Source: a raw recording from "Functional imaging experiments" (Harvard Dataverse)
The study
Two-photon imaging of one mushroom body output neuron type (MBON03, MBON04 or MBON22) in 27 tethered Drosophila, each recorded in five 5-min trials: alone, second fly out of sight, second fly just admitted, and 1 h and 2 h later. The alone trial is the control.

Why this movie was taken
It is trial 5 (2 h after a second fly entered, still together) of one adult female, head-fixed on an air-supported ball and inferred to be single-housed. MBON04 neurites express GCaMP6s and tdTomato. Three panels show one plane: top, GCaMP6s (green, calcium); middle, GCaMP6s dF/F, black (0 or less) to pale yellow (2 or more), F0 being each pixel's 20th percentile in this movie; bottom, tdTomato (magenta, calcium-insensitive). 300 frames, 1.00 s apart, 0 to 300.6 s, each a mean of 8 raw frames; 0.311 µm/pixel; orientation unknown. Aligned on tdTomato and smoothed; edges filled by reflection. Focal drift, deformation and bleaching are uncorrected, so changes shared with tdTomato may not be calcium. Contrast is set per movie. No timed stimulus; walking and encounters are not shown. The authors excluded the first minute because of possible scan-onset effects.

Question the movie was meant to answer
Does calcium in MBON04 neurites change over five minutes in a fly that has had company for 2 h, and if so where and when?

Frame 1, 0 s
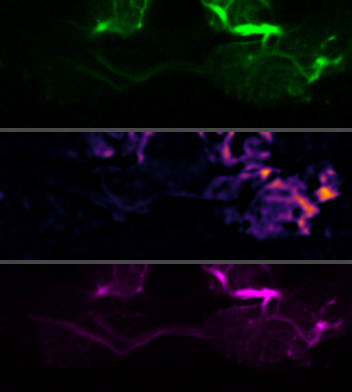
MBON04 is a mushroom body output neuron. In other work, it is described as a glutamatergic cell type, one per hemisphere, with sparse dendrites in the β'2 region of the medial lobe and dense axons on both sides of the brain [PMC4273437]. Kenyon cells drive it and PAM dopamine neurons can change the strength of those synapses, so its output can reflect experience. Here tdTomato outlines upper neurites on both sides, thicker on one, where a finely branched arbor with beaded lateral endings lies beneath them; long, thin processes cross toward the other side. Which parts are dendrite or axon, and whether they belong to the left or right MBON04, cannot be settled from this plane. GCaMP6s reports calcium, which enters during depolarization and synaptic drive. The recording asks whether that calcium changes spontaneously after 2 h of company.

At the outset, calcium appears raised most in the lateral endings and the curved branch leading to them, where dF/F reaches about 1.2 to 1.6, and less in the fine arbor, at about 0.4. The crossing processes stay near baseline although tdTomato shows them clearly, so the elevation looks compartment-specific, though dF/F is damped in dim neurites like these. Because F0 comes from this movie's own low values, "raised" means above its later or quieter moments. This could be ongoing activity, but scan onset, later bleaching or focal drift could contribute, and one frame cannot link it to company.

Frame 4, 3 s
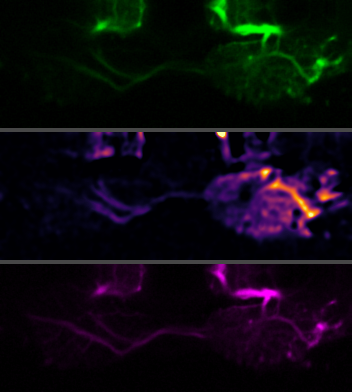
MBON04 appears to be becoming more active across connected neurites. Calcium climbs fastest between 0 and 1 s, filling more of the fine arbor and the curved branch toward the lateral endings, then stays high. The lateral endings gain little, and their brightest spot weakens slightly. The crossing processes, near baseline at the start, rise more gradually to a modest level by 3 s, so the elevation is no longer confined to the arbor side.

Spikes would cross this distance in milliseconds, so the slower rise probably reflects calcium accumulating over repeated firing, with GCaMP6s adding its own lag, rather than a travelling wave. Sustained Kenyon cell drive is one possible source.

tdTomato stays similar in the curved branch and crossing processes, favouring a real calcium increase there. It changes shape in the thick upper process, however, so the hot spot there may be tissue movement, and some of the early jump elsewhere could share that cause. Scan onset also remains a possible trigger.

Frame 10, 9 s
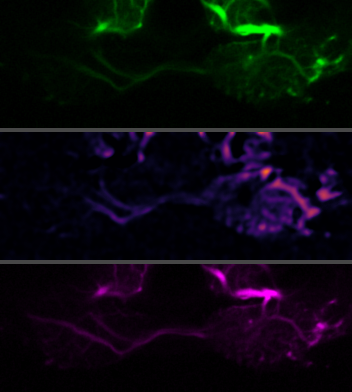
MBON04's elevated state holds for several seconds, then subsides on both sides. Calcium in the curved branch and the fine arbor stays high until about 6 s, easing slowly, then drops together between 6 and 9 s. The branch ends at roughly 0.8 to 0.9, still above its own low level. The shorter crossing process, which had joined the rise, loses about half its elevation over the same seconds, so it follows the arbor rather than staying apart from it.

The shared fall suggests that firing or drive weakened, leaving pumps and exchangers to clear calcium; GCaMP6s unbinds slowly, so firing may have dropped sooner than the signal shows.

The lateral endings seem to strengthen and peak around 6 to 7 s, but tdTomato brightens there by about the same amount, so this is probably tissue moving into focus, not calcium outlasting the arbor. From 7 to 9 s tdTomato also dims by about a tenth in the endings and branch, so movement enlarges their fall. The arbor and crossing processes drop with little tdTomato change, favouring a real calcium decrease, though settling after scan onset remains possible. The thick upper process shifts again in tdTomato as its hot spot disappears, strengthening the movement explanation there.

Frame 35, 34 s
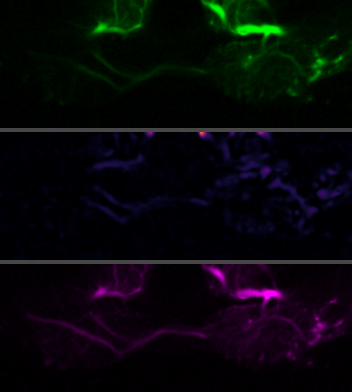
MBON04's calcium fluctuates rather than running down. The fall seen at 9 s continues to about 12 s, partly because the endings split and dim in tdTomato there, and the arbor and curved branch then recover by 13 to 14 s. They sag together to roughly half by 22 to 23 s and rebound by 26 to 27 s. The shorter crossing process sags and rebounds in step, more faintly in dF/F. Thus the fall at 9 s was a dip within a fluctuating state, and a single settling after scan onset no longer explains it well. The shared timing suggests bouts of firing or input reaching the neurites on both sides, probably from changing Kenyon cell drive.

By 34 s calcium is lowest so far, with the arbor, curved branch and endings only slightly above baseline. Drive probably fell, but tdTomato also changes: the endings break into different spots, the curved branch dims, and a horizontal neurite on the opposite side becomes clearer. A focal shift therefore accounts for part of this drop. The 22 s dip is better calcium evidence in the arbor, where tdTomato is almost unchanged; in the branch and endings tdTomato dims by about a tenth. The thick upper process bends in tdTomato at 26 s, so the hot spot beside it is probably movement.

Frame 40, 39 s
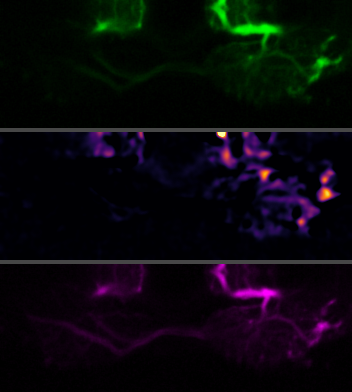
MBON04's low-calcium state persists through 36 s, with the curved branch and lateral endings only slightly above baseline. tdTomato stays in much the same shifted arrangement as at 34 s, so weak drive remains plausible, and this quiet stretch is better evidence than what follows.

Between 36 and 37 s the curved branch, lateral endings and upper neurites appear to jump together, the hottest endings passing 1.5, and then hold. A burst of firing could raise calcium this quickly, but the brain has probably moved: in tdTomato the separate endings merge into one compact cluster, the opposite horizontal neurite gives way to a diffuse patch, and the crossing processes dim. Different neurite segments now lie in the imaged plane, so most of the jump is probably not calcium. The curved branch brightens in tdTomato by about as much as the endings, so its rise is no safer. The crossing processes' apparent fall to baseline is equally doubtful.

The fine arbor gives the best sign of real activity: its calcium climbs slightly from 36 to 39 s without any tdTomato gain, suggesting weak renewed drive beneath the movement. The reversal strengthens the focal-shift reading at 34 s. The thick upper process bends again by 39 s, suggesting continuing movement.

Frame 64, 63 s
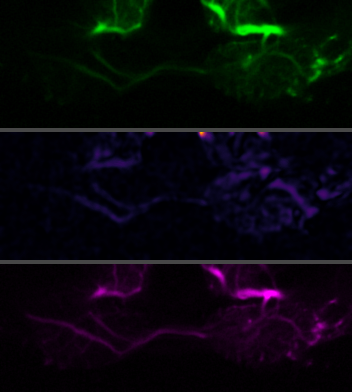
MBON04 goes through two clear bouts, with a weaker rise between them. By 42 s the curved branch has risen to about 1 and the fine arbor fills in. Branch, arbor and the shorter crossing process then decline by 47 to 49 s with tdTomato broadly similar, so this fall is good calcium evidence, consistent with weakening drive and clearance over seconds. Calcium is low around 47 to 52 s and recovers only slightly at 53 to 55 s.

The second bout builds from 57 s and peaks at 60 to 61 s, when the branch again reaches nearly 0.9, the arbor fills and both crossing processes brighten. tdTomato gains little in any of them, so renewed firing, probably from Kenyon cell drive, explains it best. By 63 s it has mostly faded.

The endings are less trustworthy: in tdTomato they form a compact cluster at 39 and 55 s, when they look hot, and separate spots at 51 and 63 s, when they look quiet. Repeated tissue movement, perhaps from the fly's own motion, probably adds to those swings. Sharper tdTomato in the crossing processes after 39 s supports a focal explanation for their earlier loss, but not for their rise at 60 s.

The quiet state at 63 s lies just beyond the excluded first minute.

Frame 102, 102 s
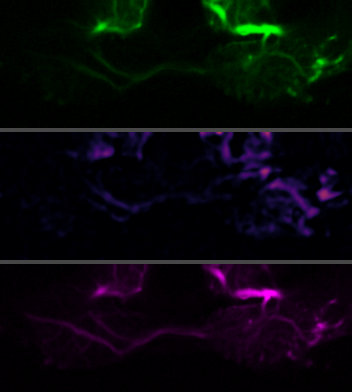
MBON04 has another full bout at 70 to 72 s, then weaker ones. In it calcium fills the fine arbor, the curved branch reaches almost 0.9 and both crossing processes brighten, while tdTomato barely changes; renewed firing, probably from Kenyon cell drive, is the best explanation. It fades by 76 s. Smaller bouts follow at about 82 s, when a modest elevation spreads through arbor, branch and crossing processes, and at 97 to 98 s, when the branch, arbor and shorter crossing process rise together. None exceeds the opening elevation in the arbor.

Other swings are less convincing. At 77 to 80 s, and again at 88 s and 92 s, the curved branch falls to baseline while isolated hot spots appear elsewhere. tdTomato shows a different oblique neurite crossing the arbor at these times, so the imaged plane has probably moved, although the arbor and shorter crossing process also lose calcium at 87 to 88 s with their tdTomato steady. The thick upper process bends again at 96 s. By 102 s branch and crossing processes hold a modest elevation and the lateral endings are raised too, but the endings' tdTomato is again more compact, so movement probably inflates that rise.

The crossing processes thus rise and fall with the arbor rather than fading for good after 88 s, which argues against unequal bleaching.

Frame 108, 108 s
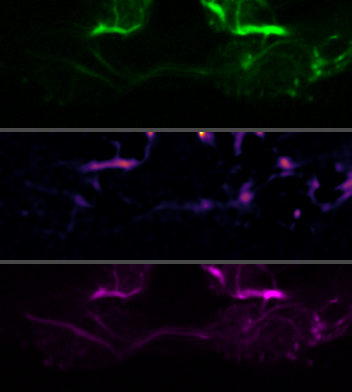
MBON04's weak bout ends over about three seconds. From 103 to 105 s calcium falls together in the curved branch, fine arbor and lateral endings, and the crossing processes fade toward baseline. tdTomato keeps nearly the same outline of branch and endings over this stretch, so the shared decline is good evidence that firing or Kenyon cell drive weakened while calcium was cleared. It also means the endings' elevation at 102 s was probably partly calcium, not only movement as I emphasized.

By 106 to 107 s the branch is near baseline, but the endings are already spreading apart in tdTomato, so the last part of the fall is less secure. The abrupt hot spots at 108 s, in the opposite upper neurite, the arbor and the endings, are probably not a new burst: tdTomato now shows an oblique neurite crossing the arbor, as at 88 s, while the curved branch dims. The brain seems to have returned to a similar displaced position, perhaps through the fly's own movement.

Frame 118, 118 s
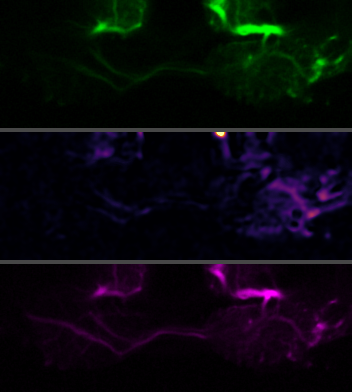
MBON04 stays quiet for most of this interval, then begins another bout on both sides. The scattered hot spots from 108 s persist with the displaced tdTomato pattern through 113 s, then fade by 115 to 116 s as that pattern shifts back. This supports tissue movement as their main source. Their dip at 109 to 111 s and recovery at 113 s are largely matched by tdTomato in the oblique neurite, which dims and brightens too, while the arbor stays at its low level, so no separate calcium fluctuation is needed.

At 116 s the fine arbor and crossing processes are near baseline. By 118 s calcium rises in the curved branch, across the arbor and in the lateral endings, whose hottest spot reaches about 0.8. The curved branch is slightly stronger in tdTomato and the endings become compact, so refocusing inflates those rises a little. The arbor's diffuse gain has no matching tdTomato increase, making it the best evidence for renewed firing or Kenyon cell input. The shorter crossing process also gains while its tdTomato stays flat, so it probably takes part.

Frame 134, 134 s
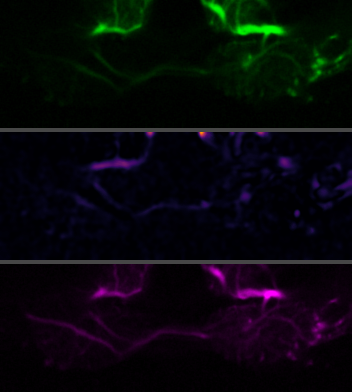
MBON04's renewed activity comes as a clear bout and a weaker one, strengthening the case that the rise at 118 s was partly calcium. By 119 to 121 s the curved branch reaches about 0.9, the fine arbor fills further and the shorter crossing process rises with them. All fade from 122 s and lie near baseline at 125 to 126 s, then partly recover at 128 to 130 s. tdTomato keeps broadly the same outline through this cycle, so intermittent firing, probably from fluctuating Kenyon cell drive, explains it better than movement alone.

The crossing processes fade at 126 s and recover at 129 s in step with the arbor, suggesting that neurites on both sides share the drive, whether they belong to one MBON04 or to the pair. One lateral ending stays raised at 126 s, through slower local clearance, local input or residual movement.

The quiet at 134 s is less secure: in tdTomato the endings split into spots, an oblique neurite reappears in the arbor and the crossing processes' junction dims. Drive may have fallen, but this resembles the earlier displaced position, which could also explain the new rise in the opposite upper neurite.

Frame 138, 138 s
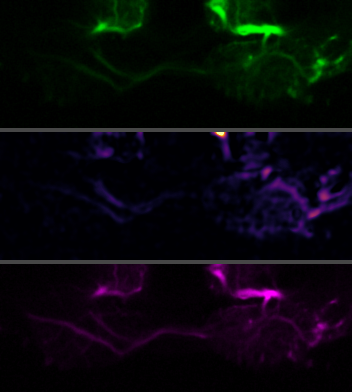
MBON04 starts another weak bout after about two more quiet seconds. Through 136 s the fine arbor stays near baseline and the curved branch is barely raised. From 136 to 138 s calcium then rises along the whole curved branch, to roughly 0.5, and spreads through the arbor below it. The shorter crossing process brightens over the same seconds while its tdTomato stays flat, so it takes part. tdTomato shows no matching gain in the arbor and only a modestly changed branch, so renewed firing or Kenyon cell input is the better explanation, with GCaMP6s accumulating signal over repeated spikes.

The earlier changes look more like tissue returning from its displaced position. The opposite upper neurite loses its elevation by 136 s, supporting the doubt about that rise, while the lateral endings heat up at 135 to 136 s, before the arbor, as their tdTomato regroups. Their further gain at 138 s may be partly calcium. The thick upper process bends at 137 s in tdTomato, so its intense hot spot is probably movement.

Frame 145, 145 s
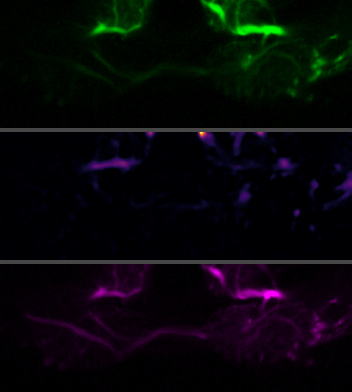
MBON04's weak bout lasts only a few seconds before calcium returns to a low level. The curved branch and fine arbor hold their elevation through 139 s, then decline together, each having lost about half of its rise by 141 s. The branch makes a small rebound at 142 s, and both reach baseline around 144 to 145 s. Through 141 s tdTomato keeps nearly the same outline of branch and endings, so this first part of the fall is good evidence that firing or Kenyon cell drive weakened while calcium was cleared. The matched timing points to a shared loss of drive rather than different local clearance.

The shorter crossing process declines more slowly, still modestly raised at 142 s, and fades by 144 to 145 s while tdTomato still shows it.

The end is less secure: from 143 s tdTomato shows the oblique arbor neurite returning and the endings splitting. The accompanying rise in the opposite upper neurite and the isolated spots at 145 s match the displaced position seen before, so they are probably movement.

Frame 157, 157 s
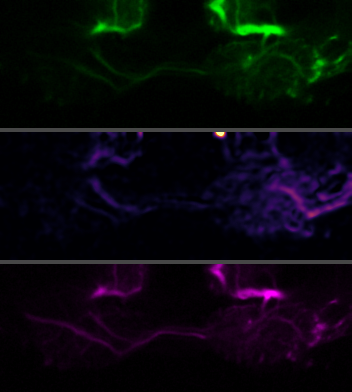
MBON04 ends this interval in its clearest bout since about 120 s, after a quiet stretch and a weaker rise. The isolated spots at 145 s persist to 147 s and fade by 149 s as tdTomato loses the displaced pattern, again pointing to movement. By 151 s calcium is modestly raised in the curved branch and faintly across the arbor; the arbor is almost back to baseline at 153 s.

Between 155 and 157 s calcium fills the whole arbor, and the curved branch and its continuation into the lateral endings reach about 1. tdTomato shows no comparable arbor gain, so renewed firing, probably from Kenyon cell drive, explains the diffuse rise best. The shorter crossing process is faint at 153 s and rises with the arbor at 157 s, further supporting its participation.

Movement still contributes: the thick upper process bends at 151 and 157 s, beside its hot spot, and the endings' compact spot at 153 to 155 s gives way to a linear pattern.

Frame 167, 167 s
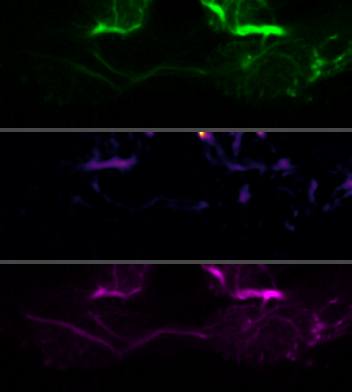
MBON04's bout peaks at about 159 s and ends within roughly eight seconds. The curved branch reaches slightly above 1 while calcium fills the arbor. Both ease at 160 s and drop sharply by 162 s, with tdTomato still outlining the branch, so weakened firing or Kenyon cell drive followed by calcium clearance is the likely cause. The branch and lateral endings regain a little at 164 s, then fade. This may be a small second burst, but the thick upper process shifts at 162 s and back by 164 s, so movement could produce it.

The shorter crossing process gains calcium at 159 s and stays modestly raised through 165 s, outlasting most of the arbor's signal. That makes its participation firmer and suggests slower local clearance.

By 167 s the arbor, branch and crossing process are near baseline. All remain visible in tdTomato, so part of this loss is probably calcium, but the endings are more split and isolated spots reappear, again suggesting displacement.

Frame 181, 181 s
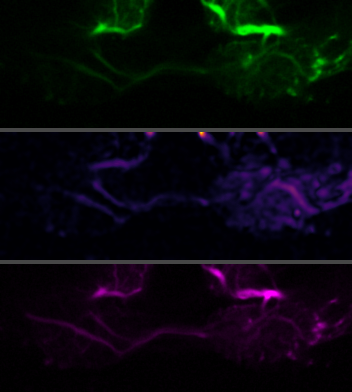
MBON04 stays quiet for about five seconds, then gradually enters another bout that reaches both sides. Through 172 s the fine arbor and curved branch remain near baseline. A faint diffuse rise begins across the arbor at 173 to 176 s and builds through 180 s, then by 181 s the arbor fills and the curved branch reaches roughly 0.6. tdTomato shows no matching arbor gain, so renewed firing or Kenyon cell drive, with calcium accumulating over seconds, is the best explanation.

Refocusing adds only part of the branch's late, abrupt gain: the isolated spots and raised opposite upper neurite mark the displaced position until 179 s, then weaken at 181 s as the oblique neurite fades and the branch strengthens by about a tenth in tdTomato. Its calcium signal rises about twice as much relative to tdTomato, so most of that step is probably calcium.

Both crossing processes climb from their low at 170 to 172 s and are modestly raised at 181 s while their tdTomato is little changed, suggesting that neurites on both sides share this drive.

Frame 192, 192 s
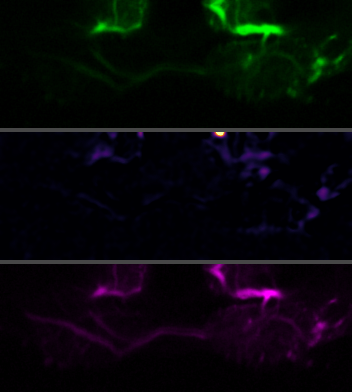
MBON04's bout proves brief: calcium falls across the arbor within about three seconds and then stays low. By 183 s the diffuse arbor signal and the curved branch have faded to slightly above baseline, and by 185 s most of the arbor is at baseline. Firing or Kenyon cell drive probably stopped soon after 181 s, with pumps and exchangers then clearing calcium.

The hot spots along the oblique neurite, strongest at 187 to 188 s with the opposite upper neurite raised, repeat the displaced pattern and are probably movement rather than a new bout.

At 192 s tdTomato again shows the curved branch and compact endings much as at 181 s, yet the branch, arbor and both crossing processes are near baseline. This near-matched comparison supports a real calcium fall in the neurites of both sides. The thick upper process is bent differently, so the match is imperfect.

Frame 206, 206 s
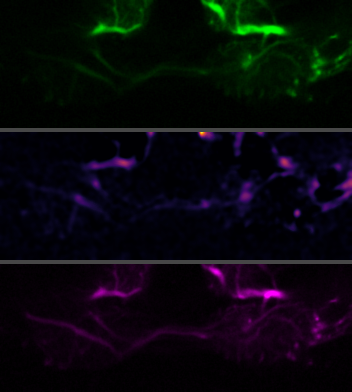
MBON04 shows only weak fluctuations, and the most striking flashes here are probably movement. At 193 to 194 s a faint rise spreads through the fine arbor, curved branch and crossing processes with tdTomato steady, consistent with a little renewed firing or Kenyon cell drive. It eases by 195 to 196 s.

At 197 s, and again at 199 s, the curved branch, lateral endings and upper neurites flare for a single second each, the hottest ending passing 1.5. tdTomato flashes with them: the branch and endings brighten by about a fifth as the endings become compact, while the crossing processes dim, and both patterns reverse within a second. Brief displacement of the brain therefore explains most of each flare. The arbor's small gain, without added tdTomato, suggests that slight extra calcium may accompany them.

From 200 to 204 s weak calcium persists on both sides, again rising faintly at 203 to 204 s.

At 206 s the arbor and branch reach baseline, while tdTomato shows the oblique neurite and split endings again. The hot spots along that neurite and in the opposite upper neurite therefore probably reflect displacement, though a small fall may accompany it.

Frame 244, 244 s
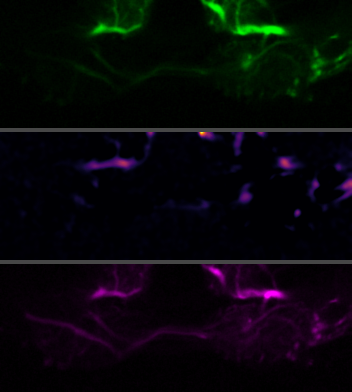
MBON04 has two strong bouts and a smaller one, then sinks to one of its quietest states. From 208 to 210 s calcium fills the arbor, the curved branch, the lateral branch and both crossing processes, holds to 211 s and is gone by 213 s. tdTomato gains almost nothing in the arbor or crossing processes, and at 209 s the branch is dimmer in tdTomato than a second earlier even as its calcium jumps, so renewed firing, probably from Kenyon cell drive, is the likely cause.

Weak rises at 217 to 220 s lead into the second bout, which builds from 223 s and peaks at 225 to 226 s across the arbor, branch and crossing processes. Again tdTomato shows no matching arbor gain. The arbor is at baseline by 230 to 231 s, but the strong hot spots show displacement there. A smaller bout follows at 236 to 237 s, with the branch and shorter crossing process rising together.

The most useful comparison is 244 s with 206 s: tdTomato is nearly identical, displaced in the same way, yet the crossing processes, lateral branch and oblique neurite are all lower. Displacement therefore sets where the hot spots appear, while calcium probably contributes to the strength of those in the arbor and lateral branch. Reduced firing fits this shared drop.

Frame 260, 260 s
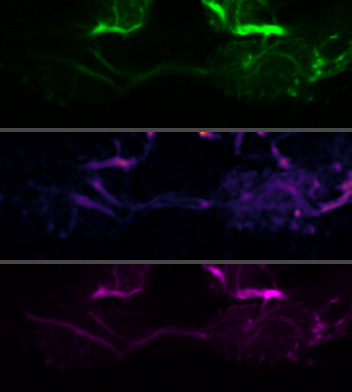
MBON04 stays in its quiet state for about 11 s, then enters a bout that reaches both sides. At 247 s the hot spots of the displaced position largely vanish, yet the arbor, curved branch and crossing processes remain at baseline, so the quiet was not simply an effect of displacement. The spots then return, without a general rise, through 255 s.

At 257 s calcium rises modestly in both crossing processes, with only a faint haze in the arbor. By 260 s it fills the arbor, the curved branch is moderately raised and the lateral branch reaches about 1, while fine neurites on the opposite side rise faintly. tdTomato shows no matching diffuse gain, so renewed firing, probably from Kenyon cell drive, is the likely cause. The curved branch is somewhat clearer in tdTomato, so refocusing adds to its rise and makes the crossing processes' apparent lead uncertain.

This recovery argues against bleaching as the main cause of the low signal at 244 s.

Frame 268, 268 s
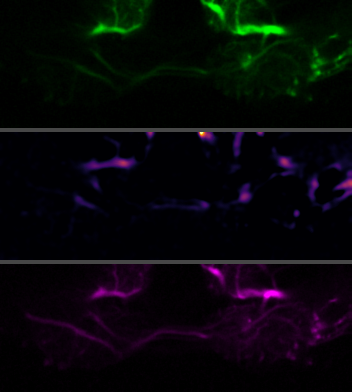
MBON04's bout ends quickly, and calcium returns to low levels on both sides. The fine arbor and curved branch hold their elevation at 261 s, fade sharply by 263 s, and are at or near baseline by 264 s. Firing or Kenyon cell drive probably stopped around 261 s, leaving pumps and exchangers to clear calcium. Both crossing processes fade over the same few seconds and stay faint at 268 s. tdTomato in the shorter one is just as at 260 s, so its loss is the best evidence for a real calcium fall beyond the arbor.

The curved branch's drop is less secure, because tdTomato shows it dimming as the oblique neurite becomes clearer. The hot spots that strengthen along that neurite, in the opposite upper neurite and in the lateral endings at 264 to 267 s repeat the displaced pattern, so they probably reflect movement rather than a new bout. The oblique neurite's weakening at 268 s is matched by dimmer tdTomato, so it too is probably a partial return of the tissue.

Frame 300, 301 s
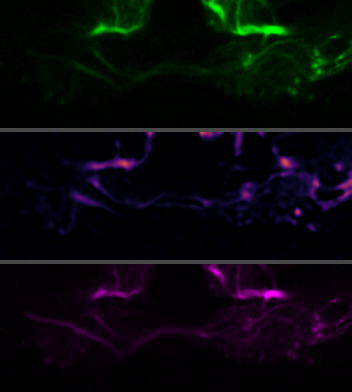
MBON04 goes through a small bout at about 271 s and a longer one from 280 to 287 s, and is rising again when the recording ends. At 270 to 272 s the arbor, curved branch and lateral branch rise modestly, then calcium is low from 274 to 277 s. From 279 s a haze spreads through the fine arbor; it stays filled from 280 to 287 s with several small peaks, and both crossing processes are raised with it. The arbor fades by 290 s and is low at 291 to 295 s, then partly refills by 299 to 301 s as both crossing processes rise modestly.

From 279 s tdTomato holds nearly the same displaced outline, without gaining in the arbor, so fluctuating firing, probably from Kenyon cell drive, explains this cycle better than movement. The hot spots along the oblique neurite and lateral branch also strengthen from 273 to 285 s relative to tdTomato, supporting a calcium contribution there; the opposite upper neurite's does not. The thick upper process still bends at 285 s.

Over five minutes, MBON04's calcium therefore changes in brief bouts shared by the arbor, curved branch and crossing processes. The crossing processes look weaker in dF/F partly because that measure damps dim neurites. Whether company shapes the bouts needs the alone trial.

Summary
MBON04 is an output neuron of the mushroom body. In other work, Kenyon cells drive it, dopamine neurons adjust those synapses, and each hemisphere has one cell with axons on both sides [PMC4273437]. Here its calcium rises and falls in bouts lasting seconds, probably because firing builds up GCaMP6s signal that pumps and exchangers then clear.

An opening elevation (0 to 8 s, peaking near 3 s) fills the fine arbor and curved branch. Calcium dips at 12 and 22 s, recovers near 14 and 27 s, and is low by 34 to 36 s. Bouts follow near 42, 60, 71, 98, 120, 138, 159, 181, 210, 226, 260 and 280 to 287 s, with smaller ones near 82, 129, 237, 271 and 300 s. Relative to tdTomato, the curved branch at 159 s matches the opening; only the arbor is clearly highest at the start. The crossing processes rise and fall with the arbor. tdTomato shows repeated tissue displacement, which explains many isolated hot spots, the upper-neurite swings and the flares at 37, 197 and 199 s.

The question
Yes, in brief bouts, in the fine arbor, curved branch and crossing processes together. The best evidence is where tdTomato stays steady: the bouts at 60, 71, 159, 210 and 226 s, the falls at 42 to 47 and 103 to 105 s, and the 181 versus 192 s comparison. There is no firm slow decline. The branch and endings lose 25 to 40% of their tdTomato, so their fading is largely focal drift, while the arbor and crossing processes return to similar low levels throughout. The opening elevation is probably a scan-onset effect: it appears at 2 to 3 s in all five trials of this fly. The alone trial also contains recurring bouts, after a quiet stretch from about 20 to 95 s, so bouts do not require company. One fly, one trial per condition and no behaviour cannot show that company changes them.

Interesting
1. After 60 s, bouts recur irregularly, about 9 to 29 s apart, with no quiet stretch like the one in the alone trial. They could reflect fluctuating Kenyon cell input, walking or arousal; some mushroom body dopamine neurons are active with walking in other work [PMC10168698]. Fairly sure of recurrence, unsure of cause. Test: align ball tracking to calcium, image Kenyon cells simultaneously, and silence them.

2. Compartments act together. Relative to tdTomato, the arbor, curved branch and shorter crossing process change within about a second of each other (correlations with the arbor 0.95 and 0.80), and the crossing signal is proportionally as large as the arbor's; it looks weak because dF/F damps dim neurites. This fits shared drive, within one cell or across the left and right pair. Moderately sure. Test: label one MBON04 at a time and image it volumetrically at high speed.

3. The brain repeatedly moves to a similar displaced position, in brief excursions at first (about 78, 88, 108 and 146 s), then for most of the last minute. A slow drift with quicker jumps on top, perhaps from posture or muscle contraction, would do this. Sure of the displacement, unsure of its origin. Test: film legs and proboscis during volumetric tdTomato imaging.

